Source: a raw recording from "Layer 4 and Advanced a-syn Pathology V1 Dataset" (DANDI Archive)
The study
Alpha-synuclein preformed fibrils, which seed Lewy-like aggregates, were injected into mouse primary visual cortex (V1), and neuronal calcium was imaged there in vivo, in layer 4 at 3-6 months and in another mouse line at an advanced stage of pathology.

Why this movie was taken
It is one of many runs collected to follow activity after injection; nobody chose it for what it shows, and it may be uneventful. It is a spontaneous activity run in live Scnn1a-Cre:GCaMP8s mouse 1087, 3 months after injection; the file does not say whether this mouse got fibrils or was a control. GCaMP8s, mainly in layer 4 excitatory neurons, brightens when they fire; it does not label aggregates. Left: two-photon fluorescence, fixed contrast. Right: same field, dF/F above each pixel's 30th percentile in this clip, black 0% to white +44%; fine speckle is noise, embossed edges are tissue motion. Raw rate 10 Hz, 4 frames averaged, so 0.4 s per frame; 150 frames, 0 to 59.6 s, an excerpt (raw frames 1885-2484 of 3000). Brief events are blurred by averaging. Frames were rigidly aligned (up to 4 px) and smoothed; bleaching is not corrected. Spatial scale not recorded; orientation may be rotated or mirrored.

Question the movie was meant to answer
What spontaneous activity do the labelled V1 neurons show at this time after injection, and where and when in the field?

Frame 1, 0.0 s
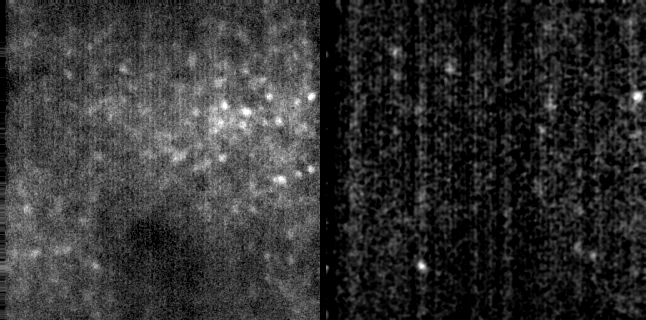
Excitatory neurons of layer 4, the main thalamic input layer of mouse V1, are being watched through GCaMP8s. When such a cell fires, calcium enters through voltage-gated channels, binds the sensor and brightens the soma, then is pumped out as the signal decays, so each flash reports a spike or short burst smeared over 0.4 s. With no stimulus, firing should come from thalamic drive, recurrent layer 4 excitation and brain state, with local inhibition keeping it sparse. The wider study asks whether seeded alpha-synuclein aggregation disturbs this balance; this mouse's treatment is unknown, and aggregates are unlabelled.

At this moment the network is mostly quiet, with a few cells active independently. Two somata stand well above their own baselines, one beside the densest group of bright cells and one far from it at the edge of the dim zone, while a handful of others are weakly raised. Most of the brightest somata in that group show little dF/F, so their brightness probably reflects high sensor expression, resting calcium or better focus rather than current firing. The dim zone is probably shadowed by an overlying vessel or poorly labelled; it cannot be read as cell loss. Neither active cell's onset can be timed, since the clip starts here.

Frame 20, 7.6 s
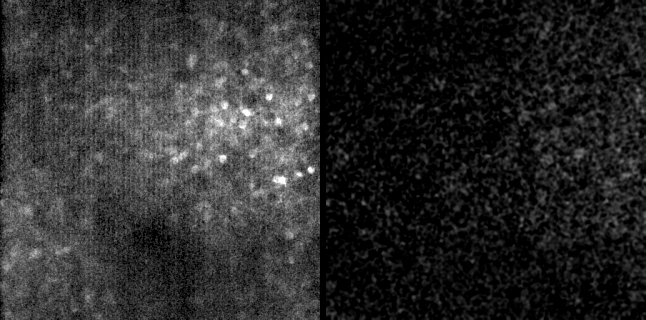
Layer 4 passes through a loosely coordinated active phase and then a sharp single-cell burst. The two cells that stood out at the start fall to about half their signal or less by 1.2 s as calcium is cleared, while one soma in the dense group, peaking at 0.8 s, outlasts them. A cell at the edge of the field beyond this group begins to rise by 2.4 s and peaks around 4.0 s. Its neighbours and a few cells in the group are then weakly raised, over a faint brightening of nearly the whole field. By 5.2 s almost all of this has gone.

At 6.8 s a soma on the dense group's margin jumps to nearly 50% above its resting level within one 0.4 s step, and one sparse-region cell is weakly raised. The burst halves in roughly half a second and is nearly over by 7.6 s, as expected when spiking stops at once. The diffuse signal at 7.6 s is the remnant of a field-wide rise that also peaked at 6.8 s; shared input could feed it, but so could a brightness change. Tissue motion distorts the opening frame and 4.4 to 4.8 s, so weak signals there are uncertain.

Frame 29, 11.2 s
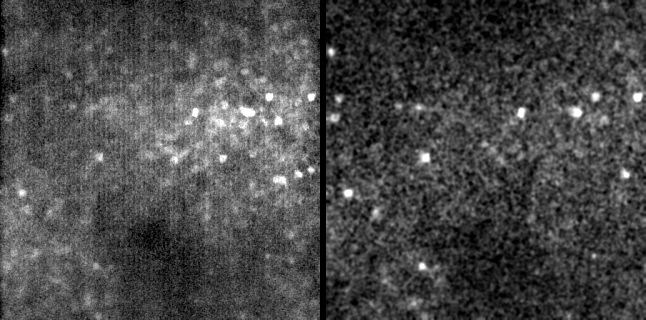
Layer 4 moves from near silence into the most widespread firing so far, recruiting cells in steps. Activity is lowest at 8.0 s, and at 8.4 s the cell that burst at 6.8 s briefly and weakly fires again. By 8.8 s one soma at the field edge beyond the dense group is rising, and by 9.6 s it is joined by another on the group's opposite flank. More cells follow at 10.0 s, several weaken at 10.4 s, and by 11.2 s about fifteen somata are clearly active, including several in the sparse region far from the group.

The first two cells stay raised for over a second, probably through repeated spiking that renews the calcium. Others dip and recover, as separate bursts would. These differing time courses favour firing over a focus shift, although the field-wide haze rising with them remains ambiguous. Scattered cells joining without a clear travelling front suggest shared thalamic or brain-state drive, with each cell reaching threshold separately. Nothing here distinguishes this from normal spontaneous activity, so it cannot be tied to pathology.

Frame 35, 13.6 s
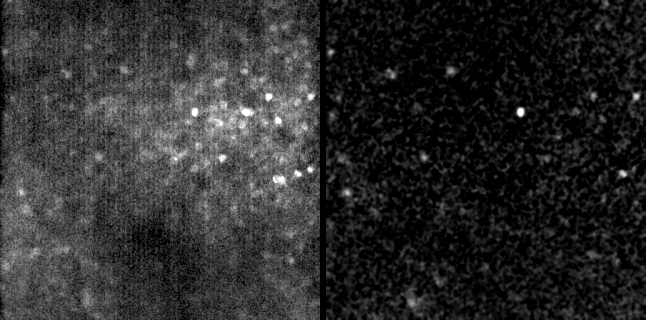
Layer 4's active phase reaches its widest extent and then slowly winds down, with some cells joining late, so the population turns over before it falls quiet. About eighteen somata are active at 11.6 s, and about ten are still raised at 13.6 s, most of them weakly. One dense-group soma weakens by 12.0 s, and a cell beyond the dim zone fades over the same step. Meanwhile two neighbours in the sparse region away from the dim zone fire in turn, the first clear by 12.0 s and the second peaking near 12.8 s, while another dense-group cell peaks around 12.4 s. Delays of hundreds of milliseconds are too long for a single synaptic relay, so these cells probably have separate spike times within a waning shared drive.

By 13.6 s the soma on the group's flank is by far the strongest. It has stayed high since 9.6 s, much longer than a single GCaMP8s decay, so it has probably kept spiking; clipping at +44% hides changes in its peak. The field-wide haze falls while the late cells rise, which strengthens the case that the somatic flashes are firing rather than a focus shift.

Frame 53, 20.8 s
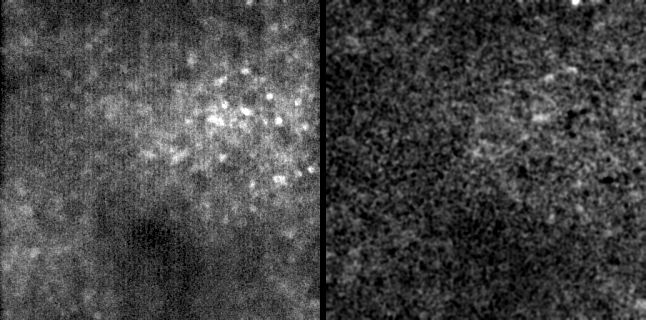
Layer 4 winds down to near silence, broken by one renewed burst, and then the tissue probably moves. The flank soma starts to fall after 14.4 s, halves by about 16.0 s and is almost gone by 17.6 s, slower than one burst should clear, so its spiking probably tapers off. A dense-group cell that peaked at 14.0 s fades over the same period. At 18.0 s the flank soma flashes back to a strong signal within one 0.4 s step and then stays weakly raised to about 20 s. Almost no other cell fires strongly with it, so this burst needs no shared drive.

By 20.8 s nearly the whole field has brightened, but several normally bright somata have dimmed below baseline and the flank soma is barely visible, while other cells look sharper. Firing cannot explain this exchange; the brain has probably shifted in depth, bringing different cells into focus. In other work arousal briefly depolarises V1 [PMC5883328], but running barely moves excitatory cells, including those in layer 4, in darkness [PMC5030095], so any neuropil response here is uncertain. The bright soma at the field's edge could be firing or newly in view.

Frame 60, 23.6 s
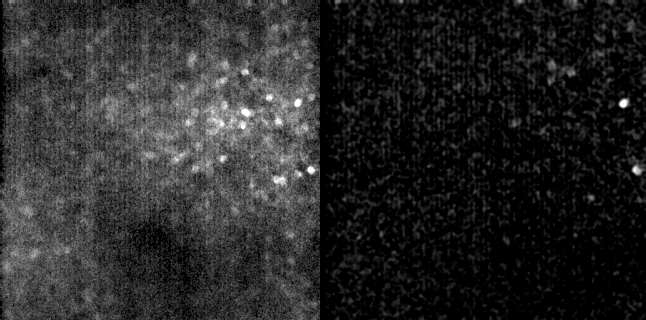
Two layer 4 neurons fire against an otherwise quiet network as the displaced tissue begins to return toward its usual depth. Field-wide brightening fluctuates and several normally bright somata stay below baseline or blurred through 23.2 s; both ease only at 23.6 s. The soma at the field's edge peaks at 21.2 s, and a second one, already faintly visible at 20.8 s, brightens until 21.6 s. Both are largely lost by 22.4 s while the tissue is still displaced, so firing is at least as likely as their being brought into view.

One cell on the outer side of the dense group is rising by 22.8 s and a neighbour further along the field's edge by 23.2 s; both are strong at 23.6 s, when the haze is at its lowest. The neighbour is the cell that led the event at 4.0 s, so it can be recruited repeatedly. Returning to the usual focus should restore these cells' baselines, not exceed them, so continued spiking that accumulates calcium is likelier. Their staggered, local activation needs no population-wide drive. Shared input or direct coupling between the two could each explain it.

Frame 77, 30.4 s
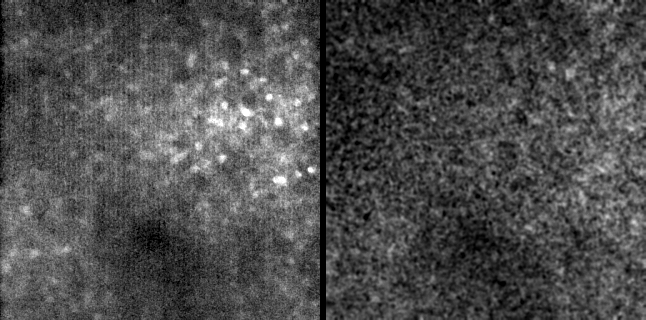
Layer 4 falls quiet after the two-cell event, and the whole field then brightens without recruiting cells. Both neurons lose about half of their signal above their surroundings by 24.8 s, and look fainter still because the whole field reaches its lowest level then. The outer cell takes until about 26 s to fade, longer than one burst should, so it probably fires a few late spikes. The edge neighbour rises modestly again at 26.4 s and stays weakly raised to about 30 s, and one dense-group cell is weakly raised from 27.2 s.

Field-wide brightening peaks at 28.0 s, subsides, and returns at 30.4 s as the strongest so far. Paired bright and dark edges on several somata at 28.0 s mark a small sideways offset, so the few spots there cannot be counted as firing. Resting somata nevertheless keep their pattern and brighten with the background, unlike at 20.8 s, so a large depth shift is unlikely. Calcium rising in most labelled structures could produce this, and so could a change in the light reaching or leaving the tissue. With almost no distinct active somata, it is not evidence of a population burst.

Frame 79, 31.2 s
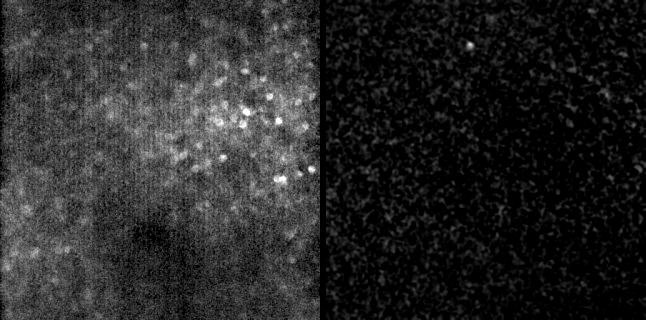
One layer 4 neuron fires alone as the field-wide brightening collapses. This cell, isolated in the sparse region away from both the dense group and the dim zone, does not stand out at 30.4 s, rises by 30.8 s and remains strong at 31.2 s, when its soma is also distinct in the raw fluorescence, about a third above its resting level. It holds its signal while its surroundings darken, so a burst of spikes is much likelier than a general brightness change.

The haze roughly halves by 30.8 s and is gone at 31.2 s, lingering briefly with a few weak spots on the dense group's outer side. Resting somata dim along with it but keep their pattern, so there is no sign that the tissue changed depth or that the active cell merely came into view. Calcium clearing together from many labelled structures could produce such a fall, as could a field-wide change in light. Either way, no population firing follows, and layer 4 returns to sparse activity.

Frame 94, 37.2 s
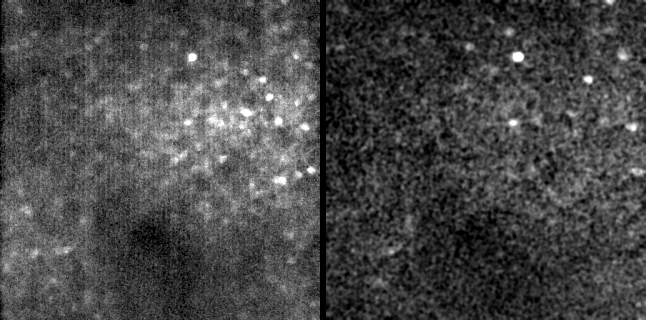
A few layer 4 neurons keep firing singly for about five seconds, and then several fire together. The isolated cell active at 31.2 s does not fall silent: it dips and rises again around 32.4 and 36.0 s, as repeated short bursts would make it. A dense-group cell probably fires at 32.4 s. One neuron on the dense group's flank brightens at 33.6 s, is strong alone at 34.8 s and dips by 35.2 s, so it was already bursting before the shared event. Field-wide brightening comes and goes without recruiting somata.

Between 36.0 and 37.2 s that flank neuron brightens strongly and about six others join it, spread around the dense group and the field's edge. The strongest, just beyond the group, climbs from 36.8 s and is now among the brightest cells in the raw fluorescence, probably through a burst of spikes. Such scattered recruitment within roughly a second fits shared thalamic or brain-state drive.

The haze rises too, but resting somata keep their pattern, so there is little sign of a depth shift, and the compact active somata far outshine the haze. The weaker ones remain uncertain.

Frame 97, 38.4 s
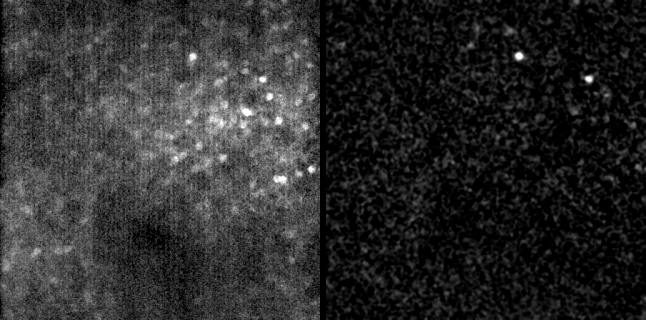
The layer 4 event shrinks from about seven neurons to two within roughly a second, so the participating cells do not stop together. The soma on the dense group's inner side loses its strong signal between 37.2 and 37.6 s, and two toward the field's edge outlast it but are gone by 38.0 s. The strongest cell, just beyond the group, stays at nearly the same high level from 37.6 through 38.4 s, so it is probably still spiking rather than just clearing calcium. A second cell at the group's margin peaks at 37.6 s and is still close to that level at 38.4 s, so it too probably kept spiking after shared drive waned.

Most of the haze goes over the same second. Resting somata dim with it without becoming sharper, so this looks like a field-wide change in light or a fall in shared calcium rather than the tissue resettling in depth. The two survivors hold their signal through this change, which strengthens the case that they fired. The cell lost within 0.4 s most likely fired only a brief burst.

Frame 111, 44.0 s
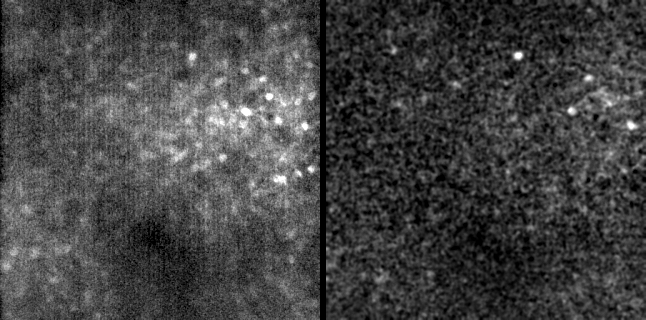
Layer 4 activity passes from the two surviving cells to a third, and then several neurons brighten together. The cell just beyond the dense group loses about a third of its signal at 39.2 s and then declines only slowly to 41.6 s, too slow for one GCaMP8s decay, so it probably keeps spiking at a falling rate. Its partner at the group's margin fades faster but fires again at 41.2 s. Meanwhile the dense group's brightest soma rises by 39.6 s, is strong from 41.2 to 43.2 s and dips at 43.6 s. It is strong at 42.0 s, when haze is low, so repeated firing is likely. Its high resting brightness therefore does not mean that it is silent or unresponsive.

By 44.0 s the cell beyond the group is strong again after starting to recover at 43.6 s, its partner rises, and a soma at the field's edge becomes strong, as shared drive could produce. The haze returns too, streaked beside the group, and active spots sit slightly toward one side of their somata, so the tissue has probably jolted sideways; depth looks little changed. The strongest cells far exceed the haze, so they are probably firing, but the streaks cannot be counted.

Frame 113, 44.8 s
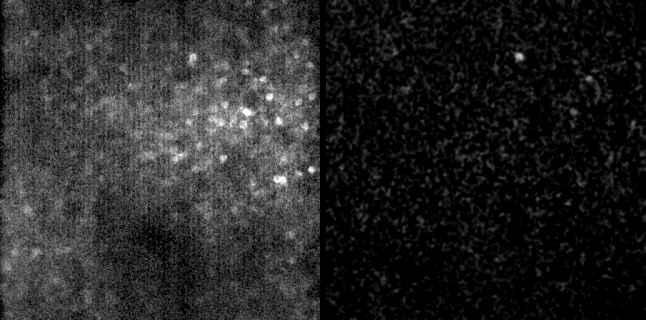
The group event collapses within about 0.8 s, and one layer 4 neuron outlasts the rest. The soma at the field's edge falls from strong to faint by 44.4 s and also dims in raw fluorescence. The dense group's brightest soma drops to weakly raised over the same step, ending a bout of activity that began near 39.6 s. The former partner fades more gradually, and the cell just beyond the group stays clearly raised at 44.8 s though weaker. It probably fired a larger burst or kept spiking slightly longer while calcium was being cleared.

The haze falls in two steps to near its minimum, and the streaks beside the group go with it, as expected once a brief sideways movement is over. Resting somata dim with the haze rather than sharpening, so there is no sign of a depth change. The surviving cell persists through this, which supports firing. The edge soma's abrupt loss could be a brief burst ending, helped by the general dimming, so it remains the least certain participant. No new cell is recruited.

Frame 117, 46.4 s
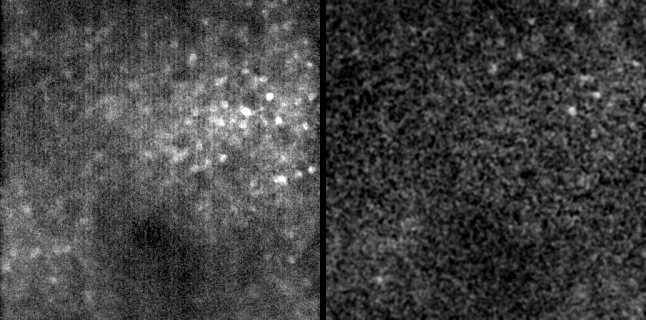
One dense-group neuron, its brightest soma, keeps layer 4 from going silent, and the whole field then brightens abruptly. The cell just beyond the group is still clear at 45.2 s, faint by 45.6 s and nearly gone by 46.0 s, as expected once spiking stops and calcium is cleared; its former partner fades earlier. Meanwhile the brightest soma, barely raised at 45.2 s, rebounds at 45.6 s and stays raised, though weaker, at 46.0 s. This happens against a nearly dark field, so renewed spiking is likely.

At 46.4 s haze appears within a single 0.4 s step, extending to the sparse region beyond the dim zone. The brightest soma stands above it and is probably still firing. A dense-group neighbour does too, but its signal lies along one edge of its soma, so a small sideways movement is the likelier cause; the weaker spots remain uncertain. Resting somata keep their pattern and brighten with the haze, which argues against a depth shift. Shared input raising calcium in many labelled structures could start this quickly, but so could a field-wide change in light; one frame cannot separate them.

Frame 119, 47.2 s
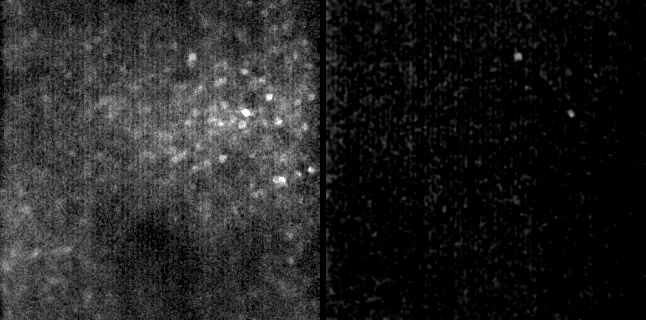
Two layer 4 neurons stay active while the field-wide brightening collapses, so the haze does not grow into a population event. The dense group's brightest soma remains strong through 46.8 s and is weaker but distinct at 47.2 s, continuing the activity it renewed at 45.6 s, probably through repeated spiking. The second is the cell just beyond the group, which had almost fallen silent. It is only faintly raised at 46.4 s, peaks at 46.8 s and is fading by 47.2 s. It rises as the haze falls and its soma also brightens in raw fluorescence, so a new burst of spikes is likelier than a shared brightness change. Its partner at the group's margin does not join this time, so the two are not locked together.

The group neighbour raised at 46.4 s is lost by 46.8 s along with the weaker spots, so its firing is doubtful. The haze is gone by 47.2 s, but the pattern of resting somata is then more disturbed than before, so the tissue is probably displaced at the end of this fall. Part of the two cells' final decline may reflect this general dimming or displacement.

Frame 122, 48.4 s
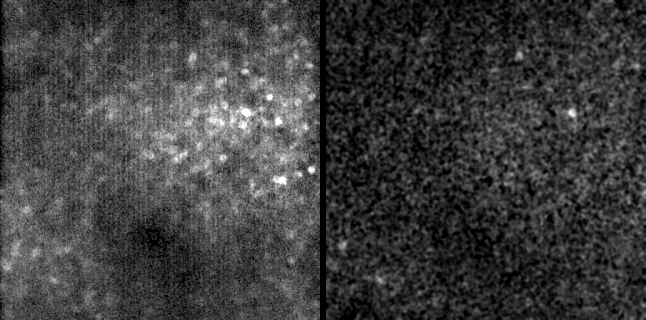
Layer 4 drops to near silence for about a second, then its most persistent neuron fires again as the whole field brightens. The dense group's brightest soma fades by 47.6 s and stays weak at 48.0 s, as expected when calcium is cleared between bursts. It rebounds within one 0.4 s step to a strong signal at 48.4 s. The soma far exceeds the surrounding haze, so a new burst is likely. Its activity since 45.6 s therefore looks like repeated separate bursts rather than one sustained discharge. The cell just beyond the group declines more gradually, and its slight rise at 48.4 s is no clearer than the haze.

Two somata in the sparse region beyond the dim zone also appear at 48.4 s. They may be responding to shared input. The resting somata match their usual pattern well at this moment, so a depth shift that revealed these cells is not evident. The nearly even haze could be shared calcium or a field-wide change in light, and few cells join it, so this is not yet a population event.

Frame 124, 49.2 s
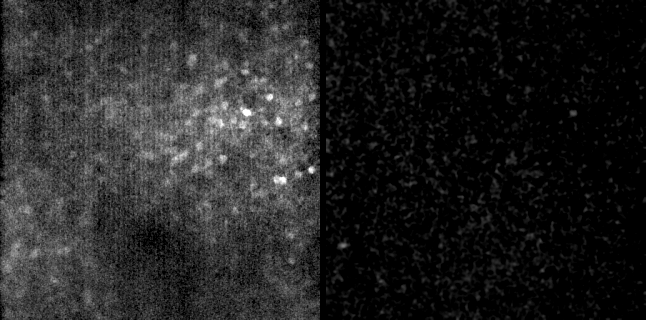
Layer 4 falls back to near silence, with two distant neurons the last to fade. The dense group's brightest soma stays strong through 48.8 s and is only faintly raised at 49.2 s, ending another short burst as spiking stops and calcium is cleared. One of the two cells beyond the dim zone brightens further at 48.8 s while the field-wide haze is already falling, then drops to a faint remnant. Its rise against the haze makes firing likely; its companion weakens by 48.8 s and stays uncertain. A dense-group cell is weakly raised only at 48.8 s.

The haze is gone at 49.2 s and raw fluorescence darkens across the field, so part of both cells' final fall reflects this general dimming rather than calcium clearance: the cell beyond the dim zone still keeps over half of its signal relative to its surroundings. Overlapping activity at opposite sides of the field could reflect shared input, but two cells could coincide by chance.

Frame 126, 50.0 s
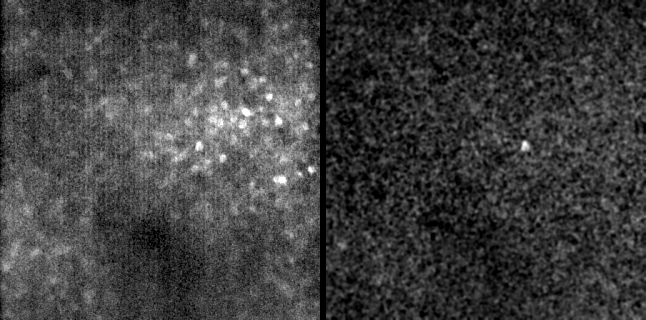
One layer 4 neuron on the dense group's inner side, toward the dim zone, fires strongly while nearly every other cell stays near baseline. It is hardly above the noise at 49.6 s, then within one 0.4 s step becomes one of the brighter somata in raw fluorescence and by far the strongest in dF/F. A rapid burst of spikes is likely, since the jump is much larger than the brightening around it. The dense group's brightest soma has lost its remnant by 49.6 s, and the cell beyond the dim zone lingers faintly before nearly merging with the background, as calcium is cleared.

Haze rises across the field in the same step, and a weak patch near the field's edge at 49.6 s does not develop. Shared calcium in neuropil and cells or a field-wide change in light could each produce this haze; resting somata keep their pattern, so a depth shift is less likely. Because only one soma stands out, the haze again comes without population firing.

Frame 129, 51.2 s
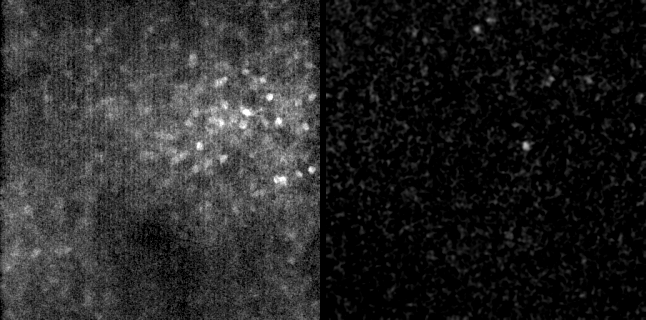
The same layer 4 neuron on the dense group's inner side stays active for at least 1.2 s, and a few weaker cells join it as the field-wide haze disappears. Its soma remains strong through 50.8 s and is smaller and dimmer, but still the clearest signal, at 51.2 s. Against its surroundings it has lost little by then, which is slow for GCaMP8s after one brief burst, so it probably kept spiking after the abrupt onset at 50.0 s.

By 50.8 s a soma in the sparse area beyond the dense group brightens, and two at the group's outer margin rise weakly. All three remain detectable at 51.2 s against a nearly dark field, which favours low-rate firing over shared brightness. A spot in the dim zone at 50.8 s does not persist clearly.

The haze lasts until 50.8 s, then collapses within 0.4 s, while the pattern of resting somata stays the same. Ebbing shared calcium or a field-wide change in light could explain this better than a depth shift, and the few weak recruits do not make a population event.

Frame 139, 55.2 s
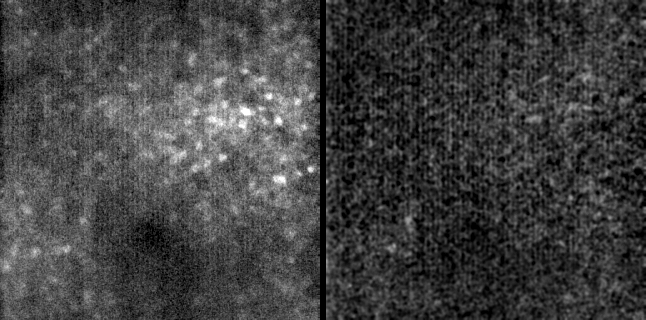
Layer 4 falls almost completely silent for about two seconds, then the whole field brightens without a clear population burst. The neuron on the dense group's inner side drops from its clear signal at 51.2 s to a barely visible spot by 52.0 s, as expected once strong spiking stops and calcium is cleared. A trace remains at its position through 54.4 s, too long for one GCaMP8s decay, so occasional spikes are possible, though it is close to noise. The three weaker recruits are gone by 52.0 s.

Haze appears within one 0.4 s step at 54.4 s, nearly vanishes at 54.8 s and returns more strongly by 55.2 s, when streaks and stretched patches cross the dense group and several of its somata blur. The tissue has probably jolted, so those patches cannot be counted as firing, although arousal-driven neuropil excitation may contribute. Two weak spots beside the dim zone, on its sparse side, are visible from 54.4 to 55.2 s; low-rate firing or a shift bringing those cells into focus could explain them.

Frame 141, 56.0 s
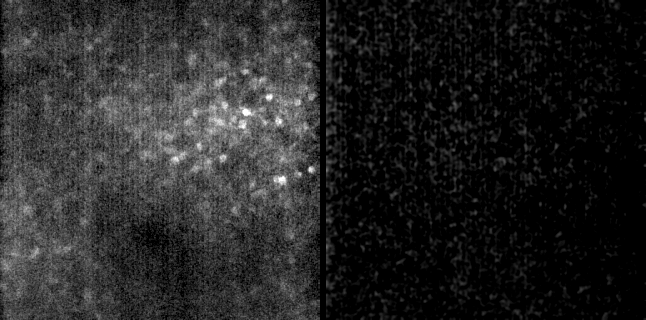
Layer 4 falls silent as the field-wide brightening collapses, and no population firing has come out of it. The stretched patches across the dense group are gone by 55.6 s while most of the haze remains, which supports reading them as tissue motion. Of the two cells beside the dim zone, one is lost by 55.6 s. The other stays compact and slightly clearer against the fading haze, so it may have fired at a low rate.

That last cell vanishes at 56.0 s in the same 0.4 s step that darkens the whole field, so its loss cannot be put down to calcium clearance alone. The outer side of the dense group falls furthest, mostly to or below baseline. The pattern of resting somata matches its usual form less well at 55.6 and 56.0 s than before, so the tissue has not settled back. Such uneven change fits the brain shifting or tilting through focus, although ebbing neuropil excitation could contribute.

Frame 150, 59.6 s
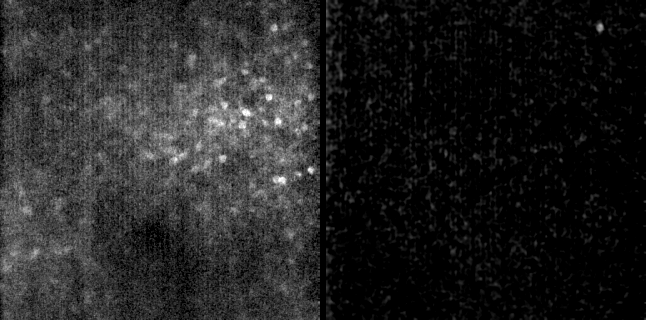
Layer 4 passes from silence through a weak, patchy active phase and ends with one neuron firing alone. Almost nothing stands out until 57.2 s, when faint haze appears mainly on the dim zone's sparse side. By 57.6 s it covers the field, with a dense-group margin cell and a few sparse-region spots weakly raised, and the partner cell at the group's margin joins weakly at 58.0 s.

The sparse-region soma nearest the field's edge, the one that fired at 48.8 s, climbs from 57.6 to 58.4 s, so it probably fires again. Broader patches beside it could be excited neuropil or out-of-focus cells. Local input may be involved, but the tissue is still slightly displaced.

By 59.2 s these signals are largely gone, while a soma beyond the dense group goes from nothing to about 40% above rest in one step. It also brightened at 21.6 s. The tissue's displacement does not change at this moment, so the cell is not simply coming into view; a burst followed by calcium clearance, weaker at 59.6 s, is likely. Across this excerpt, spontaneous activity is sparse, with occasional loosely coordinated events; without treatment identity or a control comparison, it cannot be linked to pathology.

